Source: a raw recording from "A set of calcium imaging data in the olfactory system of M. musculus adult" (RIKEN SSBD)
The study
In vivo two-photon GCaMP imaging of the adult mouse olfactory system, from sensory neurons to mitral/tufted cells, comparing activity during nasal airflow and during odors at several dilutions.

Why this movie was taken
It is one trial of a series pairing benzaldehyde or valeraldehyde (1:100) with periodic or continuous airflow. This one is valeraldehyde, periodic, one artificial sniff per 0.6 s; another listed movie has the same caption. Odor, airflow and cell type (mitral/tufted dendrites in glomeruli) are inferred from labels and signals; the GCaMP variant is not recorded. Both panels show the same 509 x 24 µm strip, 0.66 µm per pixel. Top: fluorescence, gray, fixed contrast. Bottom: dF/F against the mean of 47-52 s: black no change, red +30%, yellow +80%, white +150% or more, blue -25%, cyan -50%. The 207 frames, 0.106 s apart, each average 3 scans and cover 47.0-68.8 s of a 76 s recording. Odor onset, about 54 s, is inferred, not recorded; its end is unknown. The dF/F is blurred (4 µm), detector offset is not subtracted, and motion and bleaching are uncorrected. No structure is labeled.

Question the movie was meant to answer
Does fluorescence along the strip change during periodic airflow and around odor presentation, and if so where, when and in which direction?

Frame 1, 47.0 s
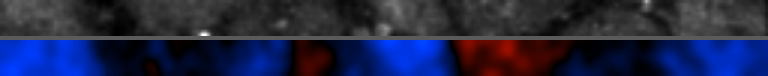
This strip probably crosses several glomeruli of the olfactory bulb, where sensory axons sharing one odorant receptor contact the apical dendrites of mitral and tufted cells. GCaMP brightens as calcium enters those dendrites during excitation, so it follows spiking and synaptic drive with a lag. Other work shows that many sensory neurons respond to airflow pressure as well as odor, so each artificial sniff can drive glomeruli rhythmically, while periglomerular and other interneurons shape the timing through inhibition. The trial asks how valeraldehyde, arriving later, changes that airflow-locked activity in each glomerulus.

At this moment, before the inferred odor onset, the glomeruli are not in a common state. One territory about 80 µm wide, a plausible glomerulus, sits modestly above its own 47-52 s average, as does a narrower patch nearby. The neuropil at both ends of the strip and just beside the broad active territory is clearly below average. Dim gaps between textured dendritic areas may be glomerular borders or vessels. Being below average need not mean inhibition: these dendrites may simply be between calcium peaks, which would fit different sniff phases in different glomeruli. A single frame cannot show that rhythm, and tissue motion could contribute.

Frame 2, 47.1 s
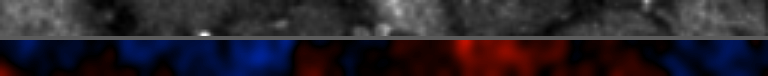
Calcium probably rose in several glomeruli within this single 0.1 s step, as one artificial sniff drove sensory axons to release glutamate onto mitral and tufted dendrites. The dendritic territory beside the active glomerulus climbed from about a quarter below its average to slightly above it. Neuropil at both ends of the strip also recovered most of its deficit, while the already active glomerulus rose only slightly further.

The rise is not shared by all: a stretch about 110 µm wide on the far side of the narrow active patch stayed below average, and part of it dipped further. That argues against a uniform brightness change and fits glomeruli with different sniff phases, set by receptor input and perhaps local inhibition. Such a quick recovery favours a trough between calcium peaks over lasting inhibition in the recovering areas. Tissue motion could still contribute, and only repetition near 0.6 s would tie the rise to airflow.

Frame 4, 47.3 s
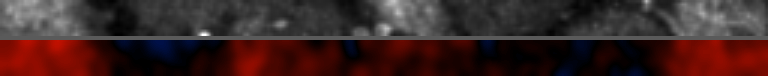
Calcium is now peaking in a different set of glomeruli, as expected if mitral and tufted dendrites follow the same artificial sniff with different delays. The opposite end, next to the lagging stretch, climbs first, from about average to 20% above it within 0.1 s, and then holds. The end beyond the curved process lags slightly, passing 9% and still rising to 16%, while the midway glomerulus has already peaked near 10% and begun to fall. The broad glomerulus that was active earlier falls back to about its average over the same 0.2 s.

The lagging stretch splits in two. Its inner part, the most depressed area at 47.1 s, reaches average and then rises about 12% above it, while its outer part first dips to 7% below and only now returns to average. It may therefore contain two glomeruli, with the inner one delayed rather than persistently inhibited. Opposite changes in neighbouring territories argue against a global brightness shift. The early glomerulus's fall is quick for GCaMP, so noise or focus motion may contribute, and one cycle has not yet repeated.

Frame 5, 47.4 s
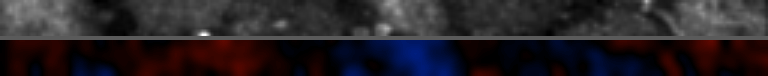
Calcium is now probably falling in the glomeruli that followed this sniff early, while the most delayed one catches up. The bright neuropil at both ends of the strip drops from 16-18% above average to near it in 0.1 s, so its high state was brief. The bright territory midway along the strip goes from about 7% above average to 7-10% below, partway to the trough expected between sniff-driven peaks. The outer part of the lagging stretch does the reverse, moving from average to about 5% above it beside its inner part, which is falling back. That favours delayed excitation over sustained inhibition there.

Reduced sensory input and feedback inhibition from periglomerular cells could end calcium entry, and the fall is quick enough to suggest a fast GCaMP variant. Tissue movement in depth probably contributes little, because a small bright structure in the strip does not follow these swings: it varies by less than 10% while the opposite end swings by about 30%. The late rise in the outer lagging stretch also rules out a uniform dimming. A full 0.6 s cycle has not yet passed.

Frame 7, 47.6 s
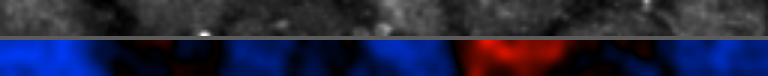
The airflow rhythm has probably begun its next cycle: both ends and the midway glomerulus are back in their troughs one 0.6 s sniff after 47.0 s. The midway glomerulus drops to about 20% below average and then starts to recover, the opposite end sinks to 20% below, and the other end stays near 13% below. The delayed stretch divides again, its inner part falling about 10% below average while its outer part returns to average. This is the first evidence for airflow locking, with a phase that differs between glomeruli.

The broad early glomerulus is excited again at this point: its dendrites jump within 0.1 s from about average to 16% above it, up to 25% in places, then hold. Its timing is similar to that at 47.0 s, but two rises do not show that each sniff drives it. In a repeat trial with the same odor and airflow this territory bursts irregularly, so occasional activity riding on the rhythm is an alternative. Small bright structures stay in place and barely change in brightness, so sideways drift is an unlikely cause and axial motion a weak one.

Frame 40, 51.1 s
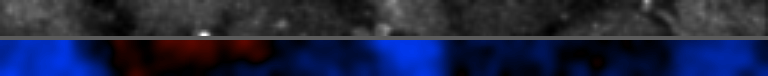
Airflow still paces the glomeruli before the inferred odor onset, and their order of firing has held over about six sniffs. The midway glomerulus rises slightly ahead of the ends, by about 0.04 s on average, and the two ends rise almost together. Peaks over these sniffs reach 15-20% above average, rather less in the latest cycle, and fall back to trough within about 0.3 s. The outer part of the lagging stretch peaks about 0.2 s after the ends, so it is modestly raised while they are low. In trials of this series with continuous airflow these rhythms are nearly absent, which ties them to the sniff pulses. A fixed bright structure hardly changes with the cycle, so glomerulus-specific phase is a better explanation than movement in depth.

The broad early glomerulus has fallen quiet: after its burst ended near 48 s, its dendrites stay near or slightly below average, with no rise like the one at 47.6 s. Its burst was therefore not part of every sniff. An occasional bout of intrinsic activity, as external tufted cells can generate, would fit, as would a brief sensory input; its return to the same level as before argues against focal drift. The inner lagging part also follows the sniffs only loosely.

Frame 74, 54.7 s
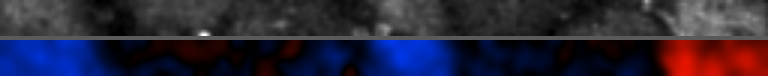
A valeraldehyde response is probably beginning in one glomerulus, the end territory beyond the curved process and farther from the lagging stretch. Through the latest sniff its dendrites kept their usual course, peaking about 12% above average with the other end and returning to average. Then, instead of reaching trough, they jump within 0.1 s to about 20% above average, up to 30% in places, above their usual airflow peaks and at the wrong phase. Sensory axons carrying a receptor sensitive to the odor could be adding glutamate release to the airflow drive.

The opposite end still swings from about 15-20% above average to 20% below. The midway glomerulus keeps the rhythm too, although its peaks have slipped from about 17% at 52 s to about 10%, before any odor effect is visible. The rise stops near the curved process, as expected at a glomerular border, and small structures hold position, making motion less likely. One frame cannot exclude a spontaneous burst, but the same territory also begins to rise at about 54.7 s in a repeat valeraldehyde trial and in benzaldehyde trials, which favours a stimulus-locked response.

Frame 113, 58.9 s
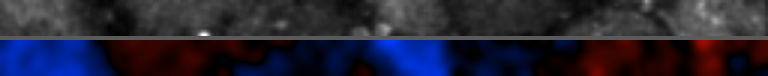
Valeraldehyde first excited several glomeruli at once, and the response has since narrowed to a few that pulse with each sniff. From 54.8 s the responsive end glomerulus stayed about 50-65% above average for nearly 0.9 s, bridging two sniffs. The dome-shaped territory inside the curved process joined within 0.2 s and reached about 50%, and the midway glomerulus peaked near 50% at 55.0 s. A single later wave, at 55.1-55.3 s, raised the broad early glomerulus, the inner lagging part and the narrow patch by about 40-45%. The opposite end and the outer lagging stretch kept only their airflow rhythm, so this was not a global brightness change. A strong first input that spreads through glomerular excitation and is then curbed by feedback inhibition would fit; receptor adaptation is an alternative.

By 58.9 s the end glomerulus leaps from about 5% above average to over 55% in 0.1 s on each sniff, peaks near 65%, and is back at about 5% some 0.3 s later. The dome pulses with it, up to about 23%, so it is probably a second responsive glomerulus. The midway glomerulus has returned to airflow-sized swings. Both responsive territories now lead the opposite end by about 0.1 s, although the end glomerulus had been in step with it before odor. Stronger receptor input could bring mitral and tufted cells to threshold sooner in each sniff. The opposite end's peaks have slipped to about 5-10%, a slight decline.

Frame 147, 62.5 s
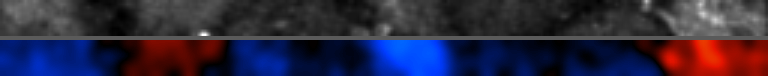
The odor response stopped and then returned, while the airflow rhythm ran on. Until 60.3 s the responsive end glomerulus kept firing with every sniff, near 65-70%, together with the dome at about 20%. After that sniff both fell, and the end glomerulus missed the next: it sank below average from about 60.7 s to 24% below near 61.3 s. The opposite end and the midway glomerulus still peaked at 61.0 s, so the sniffs had not paused. Valeraldehyde delivery had probably ended near 60.5 s: in continuous-airflow trials of this series, ten pulse responses at 0.6 s spacing stop at the same time. The dip below its earlier airflow troughs suggests inhibition or spent sensory drive just after odor.

The end glomerulus then recovered alone, to about 45% at 61.6 s and nearly 75% at 62.2 s, dropping to average between sniffs. This looks like an after-response gated by airflow, from lingering odor, receptors still activated, or rebound after inhibition. Prolonged glutamate signals after odor offset are known in some glomeruli (PMC8059884). It no longer leads the opposite end clearly, consistent with the loss of odor-pulse timing.

The dome stays silent, near or slightly below average. The broad early glomerulus gave brief bursts of 20-25% at 60.2 and 60.8 s. The midway glomerulus has weakened, reaching only about average at its best after 62 s and falling 25% below. Lateral inhibition or reduced sensory drive could explain this; the same fall in a repeat trial makes chance focal drift less likely.

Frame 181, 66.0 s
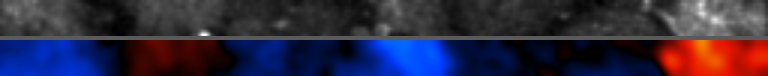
The responsive end glomerulus is still excited on every sniff about 5 s after valeraldehyde delivery probably ended, so this is a lasting after-response rather than proof of continuing odor. Its mitral and tufted dendrites grew from peaks near 75% to 85-90% by 64 s and have stayed at about 83-87%, with troughs near 15%. In continuous-airflow trials with valeraldehyde the same glomerulus rebounds after the odor pulses and then decays smoothly, without 0.6 s peaks. Airflow therefore seems to chop a slow after-response into sniffs, and may also renew it by carrying residual odor or driving sensitized receptor cells. Persistent odor-specific activity after odor is known in mouse olfactory bulb (PMC13066794), though there it was often carried by other cells.

The opposite end now rises in step with it, within about 0.02 s, as before odor, so the lead of about 0.1 s during odor has gone. The dome remains silent, which makes the after-response specific to one glomerulus.

The midway glomerulus cycles between about 5-10% and 25-29% below average, and the opposite end peaks at only about 5-10% above. Part of this decline could be weaker airflow drive or inhibition; bleaching alone is unlikely, because a fixed bright structure keeps its brightness. The broad early glomerulus rises about 10% near 65.7 s while those two are still low, another isolated burst. The outer lagging stretch remains late by about 0.2 s.

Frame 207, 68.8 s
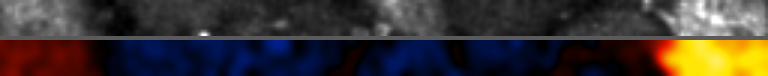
The responsive end glomerulus still fires on every sniff at the end of the movie, about 8 s after valeraldehyde delivery probably ended. Its mitral and tufted dendrites peak near 75-80% above average, fall to about 20% within roughly 0.3 s, then climb back to about 80% over the next 0.2 s. Peaks have slipped only slightly from the 85-90% of 64-66 s, so the after-response fades slowly while airflow continues. Its adaptation cannot be judged from this, because odor is probably no longer being delivered as it was.

The midway glomerulus stays in its lowered range, cycling between about 3-7% and 25% below average, with one best peak near average at 66.3 s. That is little or no recovery. A step down after odor that then holds, and that recurs in a repeat trial, fits lasting inhibition or reduced input better than steady bleaching. The opposite end still swings from about 20-25% below to 12% above average, slightly stronger than in the preceding seconds, while the outer lagging stretch remains late. The broad early glomerulus and the dome show no clear rise.

The movie thus ends with an airflow-paced after-response in one glomerulus on a background of weaker airflow rhythms elsewhere. Its restriction to one territory, and the steadiness of a fixed bright structure, leave little room for airflow-locked motion as the cause.

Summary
In olfactory glomeruli, sensory axons excite mitral and tufted dendrites; GCaMP reports the calcium that follows. From 47.0 to about 54.6 s these dendrites rose and fell with the 0.6 s artificial sniff. Glomeruli kept different phases: both ends and the midway glomerulus swung about ±15-20%, nearly together, while the outer lagging stretch peaked about 0.2 s later. The broad early glomerulus burst only occasionally.

At about 54.7 s the end glomerulus beyond the curved process began to rise, then stayed 50-65% above average for nearly 0.9 s. The dome-shaped territory and the midway glomerulus also reached about 50%, and a brief wave at 55.1-55.3 s raised the broad glomerulus, the inner lagging part and the narrow patch by 40-45%. Until 60.3 s the end glomerulus and the dome pulsed with each sniff, near 65% and 20%, about 0.1 s ahead of the opposite end. Both then stopped, and the end glomerulus fell to 24% below average near 61.3 s. From 61.5 s it alone resumed, with peaks of 75-90% until the end. The midway glomerulus settled to about 5-28% below average.

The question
Yes. During periodic airflow fluorescence changes in both directions along the strip, with local phase; in continuous-airflow trials this rhythm is nearly absent. Around the inferred odor onset the change is an increase, largest in one end glomerulus and clear in the dome and midway glomerulus, with a brief wave in others. The opposite end and outer lagging stretch show no clear increase. Afterwards the midway glomerulus decreases, and the opposite end's peaks shrink from nearly 20% to 5-12%.

A repeat trial gave the same sequence, so the odor link is strong for the first bout. Stimulus times were not recorded, but odor responses in continuous-airflow trials also stop near 60.5 s, so delivery probably lasted about 6 s. The second bout is then an after-response. Motion is uncorrected but unlikely to explain this: sideways drift is below 0.1 µm, and a fixed bright structure varies by about 2% with the sniff.

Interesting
1. The responsive glomerulus first holds a plateau of nearly 0.9 s while the dome and midway glomerulus join, then follows sniffs. Strong initial receptor input may spread through glomerular excitation until feedback inhibition restores troughs; receptor adaptation is an alternative. The plateau and recruitment repeat in a second trial, but their cause is uncertain. Record valve and nasal pressure, and image sensory axons while blocking presynaptic GABA-B receptors.

2. Pulsing stops at 60.6 s and returns stronger in the same glomerulus while other glomeruli keep the sniff rhythm, so an airflow pause is not the cause. After valeraldehyde under continuous airflow the same glomerulus rebounds and decays without pulses. Lingering odor, still-active receptor cells or rebound after inhibition could produce this, with sniffs gating it. I am confident of the sequence, not its mechanism. Switch airflow off or on after odor, and image sensory axons for the same after-response.

3. During odor the responsive glomeruli fire about 0.1 s earlier in the sniff, and the end glomerulus returns to its earlier phase afterwards. Stronger receptor drive reaching threshold sooner is a likely reason; odor arriving earlier than the pressure signal is another. The shift is the same in two trials. Vary concentration and measure the lead.

4. The midway glomerulus, excited at onset, stays weakened afterwards. Lateral inhibition through short-axon cells is possible, but in other work suppressed calcium in these dendrites usually went with reduced glutamate input (PMC8059884). Confidence in the cause is low. Silence short-axon cells and image glutamate to separate the two.

